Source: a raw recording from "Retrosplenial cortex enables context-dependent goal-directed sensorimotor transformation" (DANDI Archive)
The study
Thirsty head-fixed mice learn to lick for water after a brief whisker deflection, but only in one of two background noises; licking after a tone is always rewarded. The authors image left dorsal cortex, in some sessions aiming a blue laser at one site per trial, to ask how context changes activity flow from sensation to movement.

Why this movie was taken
It is one of many recordings, a calcium-insensitive control with laser. Awake mouse PB197; marker tdTomato (line inferred), probably no ChR2. Brightness changes reflect blood, movement or stray light, not calcium. One dF/F panel through the skull, no single cells; anterior right, lateral up, midline at bottom; top right corner outside the brain. Brown noise throughout (whisker unrewarded). Four 5 s trials are joined, so the picture jumps at 5, 10 and 15 s. Events, each with 1 s laser: 1 s whisker (laser x 83%, y 89%); 6 s no stimulus (control site off left edge); 11 s whisker (x 61%, y 89%); 16 s tone (control site). Licks logged only in the last trial (first ~16.4 s, water). 0.1 s per frame (5 averaged); pixels 27.8 µm, enlarged 2x. Each pixel's 25th percentile is subtracted; scale -3.5 to +2.9%; no haemodynamic, motion or bleaching correction for this clip.

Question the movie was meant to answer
Without a calcium indicator, does the signal change around stimuli, laser or licking, and if so where and when?

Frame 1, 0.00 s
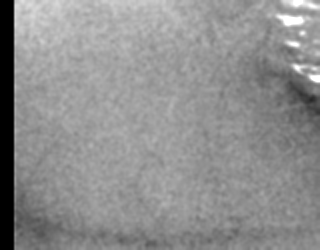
The left dorsal cortex of this awake, thirsty mouse is near its resting level, one second before the whisker is deflected. Posterior visual and parietal areas, the whisker and other somatosensory cortex, and the frontal motor areas all lie under the intact skull, bordered medially by the sagittal sinus. In trained mice, whisker input normally reaches barrel cortex through the thalamus and spreads to motor cortex, where it can lead to licking. Active neurons also dilate local arterioles within a second or two, and movement or arousal changes blood volume more widely.

tdTomato does not sense calcium, so these neurons could fire without brightening it. Haemoglobin absorbs its light, however, so more blood should dim the tissue. The experiment therefore asks how much of a "response" could come from blood, movement or laser light. Brown noise marks whisker licking as unrewarded.

For now, most of the cortex is even and close to baseline, with no focus over any sensory or motor area. The slightly darker strip along the midline probably reflects blood in the sinus, and the brighter posterior-lateral cortex a slow blood or illumination difference. The strong bright and dark patches at the anterior-lateral edge lie at or beyond the brain's border, and probably come from movement there.

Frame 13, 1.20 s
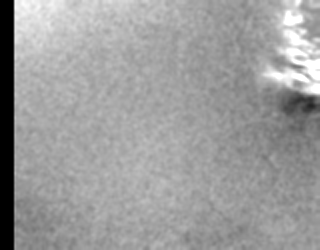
The mouse probably moved spontaneously just before the whisker was deflected. The tissue at the anterior-lateral border is nearly steady until 0.8 s, flares sharply at 0.9 s, turns dark at 1.0 s and is darkest at 1.1 s, easing by 1.2 s. Because the flare precedes the deflection and the laser, neither can have triggered it. Two reversals of sign in 0.2 s are too quick for blood, so a face or body movement that displaces tissue or changes reflected light at that edge fits better. Posterior-lateral cortex dims in the same moment, from 0.7 to 1.0 s, and recovers by 1.2 s, so the movement reached beyond the border.

The dark midline strip largely fades by 0.4 s and is brightest at 0.8 s, while the cortex lightens slightly with it. The sinus and cortex may both have held less blood, or the brain may have shifted slightly.

In the first 0.2 s after the deflection, whisker cortex shows no focal change, and the laser leaves no clear spot over medial frontal cortex. The neurons may well have fired, but tdTomato cannot report it, and a local blood response would be expected only later.

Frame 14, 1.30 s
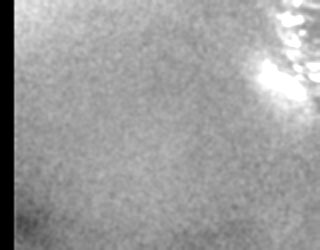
The mouse probably moves again, or carries its earlier movement further, about 0.3 s after the whisker deflection. Within 0.1 s, the dark patch just medial to the anterior-lateral border gives way to a bright one, whose soft halo reaches into neighbouring frontal cortex. A blood response would build up over a second or so and would not reverse sign this quickly, so shifting tissue or reflected light at the border fits better. The touch may have provoked this movement, but the mouse was already moving before it. The laser, already on and aimed more medially, is a less likely cause. No lick is logged in this trial.

The posterior midline corner darkens at the same moment, perhaps from a slight brain shift or a pressure change in the venous sinus.

Whisker cortex remains even. In a calcium-indicator mouse, the anterior-lateral halo could therefore be mistaken for frontal motor activity.

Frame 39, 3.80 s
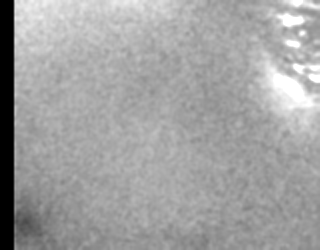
The mouse probably keeps moving in separate bouts after the whisker touch. The bright patch at the anterior-lateral border peaks at 1.4 to 1.5 s, shrinks to a remnant by 2.2 s and gives way to a dark patch at 2.3 to 2.4 s. It then swells to its largest at 2.8 to 2.9 s and shrinks again by 3.8 s. The dark interval separates two movements rather than one fluctuating flare. The second swelling follows laser-off at 2 s, so direct laser light cannot explain it. Face or jaw movement changing tissue position or reflected light remains the best guess, with no lick logged.

Posterior-lateral cortex brightens only slightly, by about 0.5%, from 2.5 to 2.9 s and is back to its earlier level by 3.6 s, so this is a brief change that accompanies the second movement.

The posterior midline corner dims repeatedly, for example at 1.4, 1.8, 3.1 and 3.7 s, and central cortex dips faintly in step. Breathing-related venous filling could do this, though the intervals are irregular and small brain movements are possible.

Whisker cortex stays within about 0.1% of its surroundings even 2.8 s after touch, so any local blood response was too small to see in this trial.

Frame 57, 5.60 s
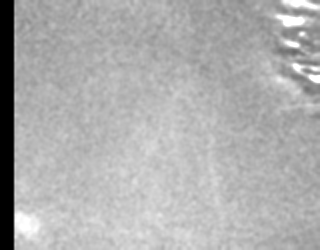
The venous sinuses probably fill with more blood late in the first trial. The cortex dims first, gradually from about 3.9 s; then the posterior midline corner and the midline strip darken abruptly between 4.2 and 4.3 s. Faint dark lines appear over medial and frontal cortex with this, as fuller surface vessels would, and the darkening eases only slightly by 4.9 s. The cortex loses about 0.7% over a broad area, as a general rise in blood volume would cause. However, the abrupt midline step comes as the anterior-lateral border turns from dark at 4.1 s to a flare at 4.3 s, so a movement that raises venous pressure or tilts the brain could contribute. The laser has been off for over 2 s.

The reversal at 5.0 s is the join to another trial, not a vascular response. This trial starts with a bright posterior corner and faint bright lines, the clearest along the course of the frontal line that was dark at 4.4 s. The same vessel now probably holds less blood. The dark anterior-lateral border fades by 5.6 s, before the 6 s laser, so the border again changes spontaneously, probably with movement.

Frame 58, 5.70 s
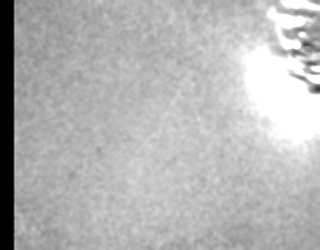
The mouse probably makes another abrupt, spontaneous movement, this time with no stimulus at all. Within 0.1 s the anterior-lateral border flares far beyond the faint patch seen at 5.6 s, and a smooth halo spreads over adjoining frontal cortex. The laser is still 0.3 s away and this trial has no whisker touch or tone, so none of these is needed for the flare. That weakens the earlier suggestion that touch provoked the similar one at 1.3 s.

The bright posterior midline corner largely vanishes in the same 0.1 s. Flare and corner dimming also coincided at 1.3 s and around 4.3 s, so a movement may shift the brain or raise venous pressure. The link is loose, however, because the corner also dimmed at 1.8, 3.1 and 3.7 s without a new flare, as breathing or spontaneous venous pressure changes might cause. Arteriole dilation would be too slow. The halo's smoothness suggests that reflected or stray light contributes at the border. The remaining cortex, including whisker cortex, shows no comparable focus.

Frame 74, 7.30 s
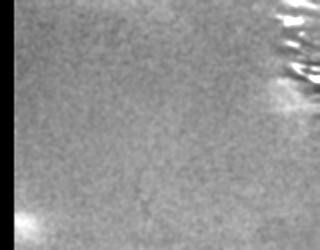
The mouse's cortex probably takes on more blood after the movement at 5.7 s. Dimming begins about 6.1 s, 0.4 s after the flare, and reaches its lowest around 7.0 s, with slight recovery by 7.3 s. Nearly the whole cortex loses a similar 1.1 to 1.4%, and a thin, curved dark line emerges over medial cortex at 7.0 s. That breadth and delay fit movement- or arousal-related filling, with haemoglobin absorbing more tdTomato light, and the line fits a fuller surface vessel. Posterior-lateral cortex follows a different course: it brightens at 6.4 s, then plunges within 0.1 s to its darkest at 6.5 to 6.6 s before recovering, so a passing shadow or tilt is likelier there.

The anterior-lateral flare persists to 6.8 s, shrinks by 7.0 s and nearly vanishes by 7.3 s, as if a sustained movement or posture ended. The control laser, on from 6 to 7 s, started after the flare and cannot have caused it.

The posterior midline corner fades at 6.3 s, is bright from 6.5 to 6.9 s despite the flare, fades at 7.0 s and returns from 7.1 s. It therefore follows neither the flare nor the laser, and changing venous filling or small brain shifts remain possible.

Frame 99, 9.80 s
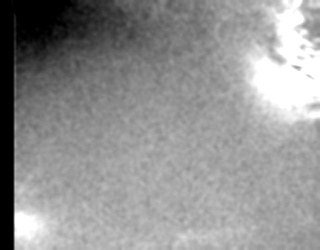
The mouse's cortex probably loses the extra blood it took on around 7 s. It brightens gradually to a plateau at about 8.3 to 9.0 s, and thin bright lines appear over medial and frontal cortex between 7.9 and 9.0 s. The lines follow the tissue's brightening and have no clear dark partner, so surface vessels holding less blood fit better than a shift. From about 9.2 s the cortex dims again, leaving a faint, diffuse brighter area over its centre, so blood volume may be fluctuating slowly without a stimulus.

Faster events probably reflect movement. The anterior-lateral border darkens briefly at 7.6 s, flares at 7.7 s, subsides by 8.1 s, and starts to flare again at 9.7 s. At 9.8 s posterior-lateral cortex turns deeply dark within 0.1 s, and the darkness reaches along the lateral edge toward auditory cortex. This is far too fast and strong for arteriole dilation. An ear or body part blocking light, or tissue tilt, is likelier, as at 6.5 s. The laser ended at 7 s.

The posterior midline corner fades at 8.2, 8.7 and 9.3 s without a flare and is bright during both flares, so it does not depend on the border movement.

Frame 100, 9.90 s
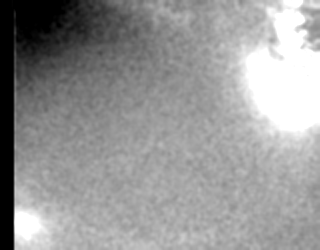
The mouse's movement is probably still building, 2.9 s after the control laser ended and with no touch or tone in this trial. Within 0.1 s the anterior-lateral flare spreads medially and posteriorly into neighbouring frontal cortex with a smooth, rounded front. Dark details at the border are swamped, and the one streak still visible pales but hardly shifts. Added light, perhaps reflected from a moving snout, paw or the skin edge and scattered by the skull, therefore fits better than the tissue displacement I favoured at first. Clipping hides the flare's core, so some displacement could still contribute.

Posterior-lateral cortex stays deeply dark and the posterior midline corner stays bright, so both belong to a state held for at least 0.1 s. Central cortex, including whisker cortex, barely changes, which argues against a cortex-wide blood response at this moment. With a calcium indicator, this flare could pass for frontal motor activity without any stimulus.

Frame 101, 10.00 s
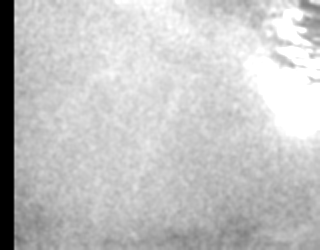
This is the join to the third trial, so the mouse's cortex did not brighten in 0.1 s, and the loss of the dark posterior-lateral area and bright posterior midline corner is not a recovery. The mouse begins this trial with nearly all of its dorsal cortex above baseline, a second before the whisker touch and laser. Lower blood volume probably contributes, since less haemoglobin would absorb less tdTomato light, and the faint bright lines over central and posterior cortex could be surface vessels holding less blood. Uncorrected bleaching or a change in illumination could also raise the start of a trial, so a single frame cannot settle this.

The midline strip is relatively darker in patches, perhaps because the sagittal sinus holds more blood or lies slightly shifted. The anterior-lateral border is already flared, so the mouse is probably moving or holding a posture that reflects light there. Any dimming after the touch must therefore be judged against this raised starting level, because a slow return toward baseline could mimic a blood response.

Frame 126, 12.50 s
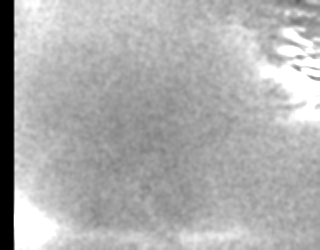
The mouse's cortex dims before the whisker touch, so touch and laser cannot explain that fall. Medial frontal cortex, the midline strip and the posterior midline corner darken together at 10.1 s, within 0.1 s, and most of the rest follows by 10.7 s. The sinuses may fill suddenly, but so fast a step also suggests movement or a pressure change. From 10.5 s the corner is very bright, and fine paired bright and dark details appear over lateral and frontal cortex. They show that the brain, skin or bone is slightly displaced in this trial.

After the touch at 11 s, the cortex stays dim until 11.3 s. At 11.4 s the anterior-lateral border flares briefly and the cortex brightens, most toward its edges, until about 12.0 s. The midline strip and two thin, curved lines over medial and frontal cortex brighten too, probably because the sinus and surface vessels hold less blood, although the displacement may add to it. From 12.1 s the cortex dims and the lines weaken, while the midline stays bright after the laser ends at 12 s and no spot marks the laser site.

Central cortex stays darker than its edges to 12.5 s. A touch-evoked rise in blood could have this timing, but the dimming is broad, and whisker cortex does not depart from its surroundings.

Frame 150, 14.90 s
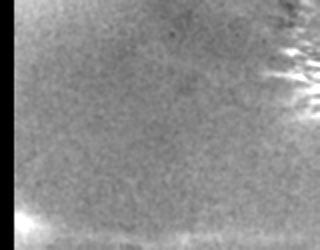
The mouse probably makes another large movement 1.8 s after the touch, but its cortex had already dimmed by then. Between 12.1 and 12.7 s most of the cortex loses nearly 1%, and the central dark area is already about as deep before the anterior-lateral flare starts at 12.8 s. The flare therefore did not cause that dimming. It follows the smaller movement at 11.4 s by about 0.7 s, so movement-related filling with blood is possible. A touch-evoked response is less likely, because whisker cortex dims no more than its neighbours and the first touch produced no such fall.

The flare expands into frontal cortex by 12.9 s, is largest at 13.2 s, when lateral cortex brightens and the posterior midline corner fades for a single 0.1 s, and collapses to streaks by 14.1 s. It begins well after laser-off, and no lick is logged.

Central cortex recovers from 13.1 s and is even by 13.7 s. A thin, curved line over medial cortex and another over posterior cortex stay bright until about 14.1 s, then fade as nearly all the cortex dims by 14.9 s. Surface vessels that briefly hold less blood, then refill, fit this sequence, and the lines have no dark partner that a sideways shift would produce. Illumination could contribute to the late dimming.

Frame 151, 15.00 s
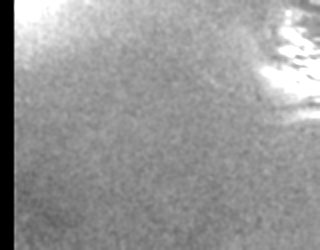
This is the join to the fourth trial, so the mouse's cortex did not change in 0.1 s, and the loss of the bright posterior midline corner and midline strip is not a venous response. The mouse begins this trial probably already moving or holding a posture that sends light to the anterior-lateral border, which is flared a second before the tone and control laser and about 1.4 s before the first logged lick. Neither stimulus nor licking is needed for it.

Posterior-lateral cortex is strongly bright, fading smoothly toward the centre. The same area was deeply dark at 9.8 s, so a shift in brain tilt or illumination fits better than low blood volume alone. The posterior medial cortex is slightly dim, perhaps from more blood near the sinus.

Central cortex, including whisker cortex, is nearly even. It therefore offers the cleaner baseline for tone and licking, whereas flares at the border will be hard to assign to licking.

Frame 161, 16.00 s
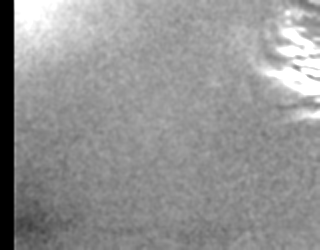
The mouse probably holds one posture through the last second before the tone, because the pattern at the anterior-lateral border stays largely the same. The flare's medial edge draws back a little by 15.2 s and then holds, and its streaks keep nearly the same places. In earlier trials this border swelled and collapsed within tenths of a second, so a body part or skin edge reflecting steadily fits better than ongoing movement. Posterior-lateral cortex stays bright as well, consistent with a sustained tilt or illumination offset.

The posterior midline corner is less stable even in this quiet second: it darkens at 15.3 s, eases by 15.8 s, darkens again at 15.9 s and is easing at 16.0 s. Because the border is steady meanwhile, this points to something other than face or body movement. Breathing-related changes in venous filling could do it, but two dips cannot establish a rhythm, and small brain shifts remain possible.

Central cortex, including whisker cortex, remains even. At 16.0 s, as tone and control laser are due, no new focus appears, though this is too early to exclude a response.

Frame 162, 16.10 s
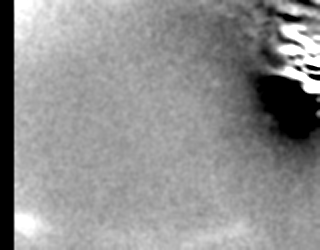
The mouse probably breaks its held posture about 0.1 s after tone onset, perhaps in a startle or as its face and jaw prepare to lick. The anterior-lateral border loses much of its flare to a deep dark patch, and neighbouring frontal cortex dims in a smooth gradient. The first lick is logged about 0.3 s later, so tongue contact cannot be the cause. In another tdTomato mouse the border also turned dark about 0.1 s after the cue in all three rewarded lick trials examined, and only briefly in one unlicked touch trial. That favours a movement belonging to the lick response, with a possible startle at its start.

Arteriole dilation is too slow for this, and added laser light would not darken tissue. The posterior midline corner flips from dark to bright and the midline strip lightens by over 1%, as if the draining veins lost blood, although so quick a step also fits a pressure change or brain shift. The control laser is not needed: in a laser-free recording of this mouse the corner swings as widely.

Central cortex, including whisker cortex, lightens only slightly and diffusely. With a calcium indicator, this frontal dimming could pass for tone-evoked suppression.

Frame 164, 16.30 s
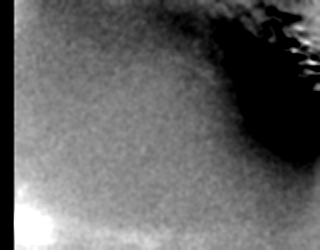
The mouse is probably moving its face, jaw or body into its first lick, and the movement grows right up to the contact logged near 16.4 s. The anterior-lateral dark area enlarges by 16.2 s, then more than doubles by 16.3 s, spreading into frontal cortex and along the lateral edge. Because it keeps growing for 0.2 s, lick preparation now seems likelier than a brief startle. The bright streaks hold their places to 16.2 s but then break into small remnants, so tissue or skin displacement may now add to shadowing or lost reflection.

Posterior-lateral cortex also loses its brightness by 16.3 s, consistent with the tilt or illumination offset ending. The posterior midline corner keeps brightening, which a steady laser beam would not do, and the midline strip stays bright. In mice that start to run, the large midline veins lose haemoglobin before cortical blood volume rises (PMC11931294). A similar emptying could begin here, although the speed still suggests a mechanical share.

Central cortex, including whisker cortex, falls by up to about 1% without a focus. Arteriole dilation is hardly due, so spreading shadow probably accounts for most of it. With a calcium indicator, the frontal darkening could masquerade as pre-lick suppression.

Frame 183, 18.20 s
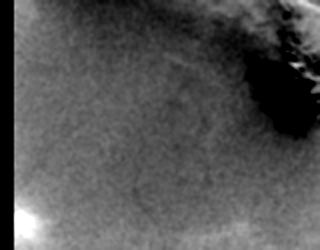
The mouse's cortex probably takes on more blood after the first lick, on top of a much larger movement effect. Central cortex is already slightly dim at 16.6 s, from the pre-lick fall, and then loses a further 1.5% or so to 17.9 s. That later loss is nearly the same over whisker, medial and midline areas, so it has no separate focus in whisker cortex and is not simply the edge shadow spreading. A thin, curved dark line over medial cortex, clearest around 17.1 s, fits a fuller surface vessel. Arousal, licking and reward could all drive this filling.

The midline strip is brightest at 16.7 s, before the main dimming, and has faded by 17.3 s. Midline veins emptying first and cortex filling afterwards is the order described at locomotion onset (PMC11931294), although a brain shift could brighten the strip too.

The anterior-lateral darkness retreats by 16.7 s, sweeps along the whole lateral edge by 16.8 to 17.0 s and holds to 17.9 s. By 18.2 s it has receded from the posterior edge but still covers the anterior border. A posture held while drinking, shading or tilting that edge, is likelier than blood. The posterior midline corner shrinks gradually as the whole cortex dims, with no clean step at laser-off, and persists to 18.2 s.

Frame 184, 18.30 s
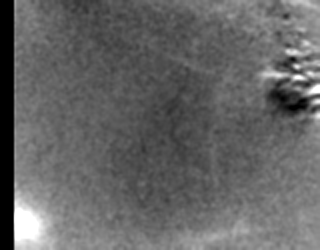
The mouse probably drops the face or body posture it held while drinking, or pauses between movements. Within 0.1 s most of the deep anterior-lateral darkness vanishes, and frontal cortex and the lateral edge return to nearly the level of the rest. Blood could not drain this fast, so a lifted shadow or restored reflection fits best. The alternating bright and dark streaks and small dark patch left at the border suggest that skin or tissue there is still slightly displaced.

Central cortex stays broadly dim, now darker than its surroundings, with no separate focus in whisker cortex. Because this outlasts the shading, increased blood after licking and reward becomes likelier, although the thin bright and dark lines there could also mean a slight brain shift. The posterior midline corner stays bright 1.3 s after laser-off, so it needs a source other than the laser.

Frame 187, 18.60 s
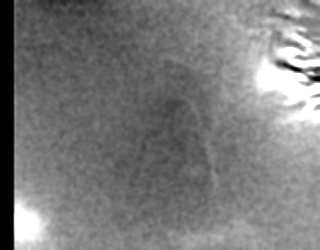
The mouse probably makes a rapid series of face and body movements after drinking, while the broad dimming of its central cortex persists. Posterior-lateral cortex plunges into darkness at 18.4 s, is about half recovered at 18.5 s and close to its earlier level by 18.6 s, far too briefly for blood to fill and drain. An ear or other body part passing through the light fits better, which supports that reading of the similar darkness at 9.8 s.

The anterior-lateral border lightens at 18.4 s, redarkens at 18.5 s, then flares into frontal cortex by 18.6 s. Its streaks also rearrange, so displaced skin or tissue probably adds to reflected light. This flare follows the posterior shadow, so the two are separate events here. Later licks could contribute, but the laser ended 1.6 s ago.

Central cortex stays dim through these reversals, with only a slight rise by 18.6 s, consistent with slower blood filling. Yet the thin, curved line along its anterior side brightens while the tissue is still dim. The line has no dark partner alongside, so that vessel probably starts to lose blood before the tissue around it, although a slight brain shift remains possible.

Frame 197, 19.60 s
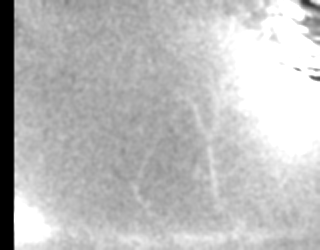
The mouse's cortex probably loses the extra blood it gained after licking, roughly 2.5 to 3 s after the first lick. Central cortex brightens gradually, gaining about 1.9% from 18.6 to 19.6 s and passing its pre-lick level. The midline strip and the thin lines over medial and frontal cortex brighten too, and the frontal line shows a Y-shaped fork from 19.1 s, as a branching surface vessel would. The lines stay in place without dark partners and strengthen steadily as the tissue lightens, so vessels holding less blood fit better than a brain shift. The anterior line led the tissue and the medial line turns bright about half a second after it, so different vessels may empty at different times.

Movement continues on top of this. Posterior-lateral cortex darkens again at 18.7 to 18.8 s, recovers by 18.9 s, and dims more weakly at 19.1 to 19.2 s, in brief shadows about 0.3 to 0.4 s apart. Repeated jaw, head or body movement could do this, with no licks beyond the first resolved here.

The anterior-lateral flare grows, with reversals, until 19.6 s, probably as a shifting posture reflects more light. Its scatter could lift nearby frontal cortex, but would not sharpen distant vessels. Whisker cortex shows no separate focus.

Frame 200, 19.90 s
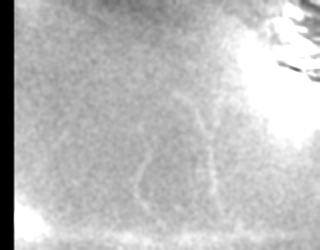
The mouse's cortex stays in its low-blood phase as the trial ends, about 3.5 s after the first lick. Central cortex remains light and even, roughly half a percent above its level before the tone, so the recovery has overshot. The curved lines over medial and frontal cortex persist, with the frontal line's fork still visible at 19.9 s. Their contrast holds nearly constant and their course is unchanged, which supports surface vessels holding less blood more than brain shift or pulsation.

Movement or posture is still changing at the edges. The anterior-lateral flare fluctuates but stays large, while the lateral edge behind it darkens slightly from 19.8 s, perhaps the start of another shadow or tilt, since blood would not act so locally and quickly.

Whisker cortex again shows no separate focus. In these four trials, then, the calcium-insensitive signal changes most with movement at the border and, more slowly and broadly, probably with blood; neither laser nor touch produces a clear local response.

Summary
In this mouse tdTomato ignores calcium, so the cortex changes brightness only through blood that absorbs light, movement, or stray light. Two kinds of change dominated. Fast changes arose at the anterior-lateral border, probably as the face, jaw or body moved. It flared before any stimulus (0.9 s, 5.7 s), long after the laser (2.6 to 3.0 s, 9.8 s), and after touch (12.8 to 13.5 s). In the fourth trial it darkened at 16.1 s, spread by 16.3 s before the first lick, and mostly cleared at 18.3 s. Slower changes covered nearly all the cortex by 1 to 1.5% and probably reflect blood volume: dimming from 6.1 to 7.0 s after movement, from 12.1 to 12.7 s, and from about 16.7 to 17.9 s after licking, with recovery by 19.6 s. The midline strip brightened at the lick movement before the cortex dimmed, and it and the surface vessels brightened again during recovery, as if holding less blood. Passing shadows, brain tilt or uneven light probably shaped the posterior-lateral cortex. Jumps at 5, 10 and 15 s are trial joins.

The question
The movie answers this partly. The signal clearly changes without a calcium indicator, most strongly at the anterior-lateral border and adjoining frontal cortex. At 5.7 s it flares with no stimulus or laser, so similar flares cannot be assigned to touch. Around the tone and lick it darkens about 0.1 s after tone onset and before tongue contact (16.1 to 16.3 s), and central cortex dims over the next 1.5 s. Whisker cortex stays within about 0.15% of its surroundings after both touches, so the dimming at 12.1 to 12.7 s is broad, not local. No laser spot appears at either cortical site. The posterior midline corner does not follow the laser, and swings as widely in a laser-free recording of this mouse. With four single trials and one lick trial, timing relative to events is suggestive, not proven.

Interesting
1. Thin, curved lines over medial cortex brighten as the tissue lightens, at 7.9 to 9.0, 11.5 to 12.1, 13.1 to 14.1 and 19.1 to 19.9 s, and the same courses turn dark at 4.4 s and, for the medial line, 7.0 and 17.1 s. Surface vessels may fill and empty with movement, or oscillate spontaneously. I am moderately confident, because the lines lack dark partners, but small brain shifts occurred in the third trial. Green reflectance imaging or two-photon measurement of vessel diameter, with motion tracking, would test it.

2. Frontal cortex darkens before the first lick while the midline strip brightens. In another tdTomato mouse all three lick trials examined, after tone or rewarded touch, show the same pair, with bright veins joining the midline. The mouse may make a preparatory face or jaw movement that shades the border, while midline veins empty, as they do at locomotion onset (PMC11931294). My confidence is moderate for the movement and low to moderate for the veins. Face video aligned to many trials, including misses, reflectance imaging, and an opaque shield around the skull would test it.

3. The posterior midline corner switches within tenths of a second, without a fixed relation to the flares or laser. It often dips about every half second, and central cortex dips faintly with it in the first two trials. Breathing-related venous pressure could explain it, but the rhythm is not regular enough to be sure; brain shift remains possible, and my confidence in a venous cause is low. Recording breathing, neck muscle activity and reflectance would separate these.

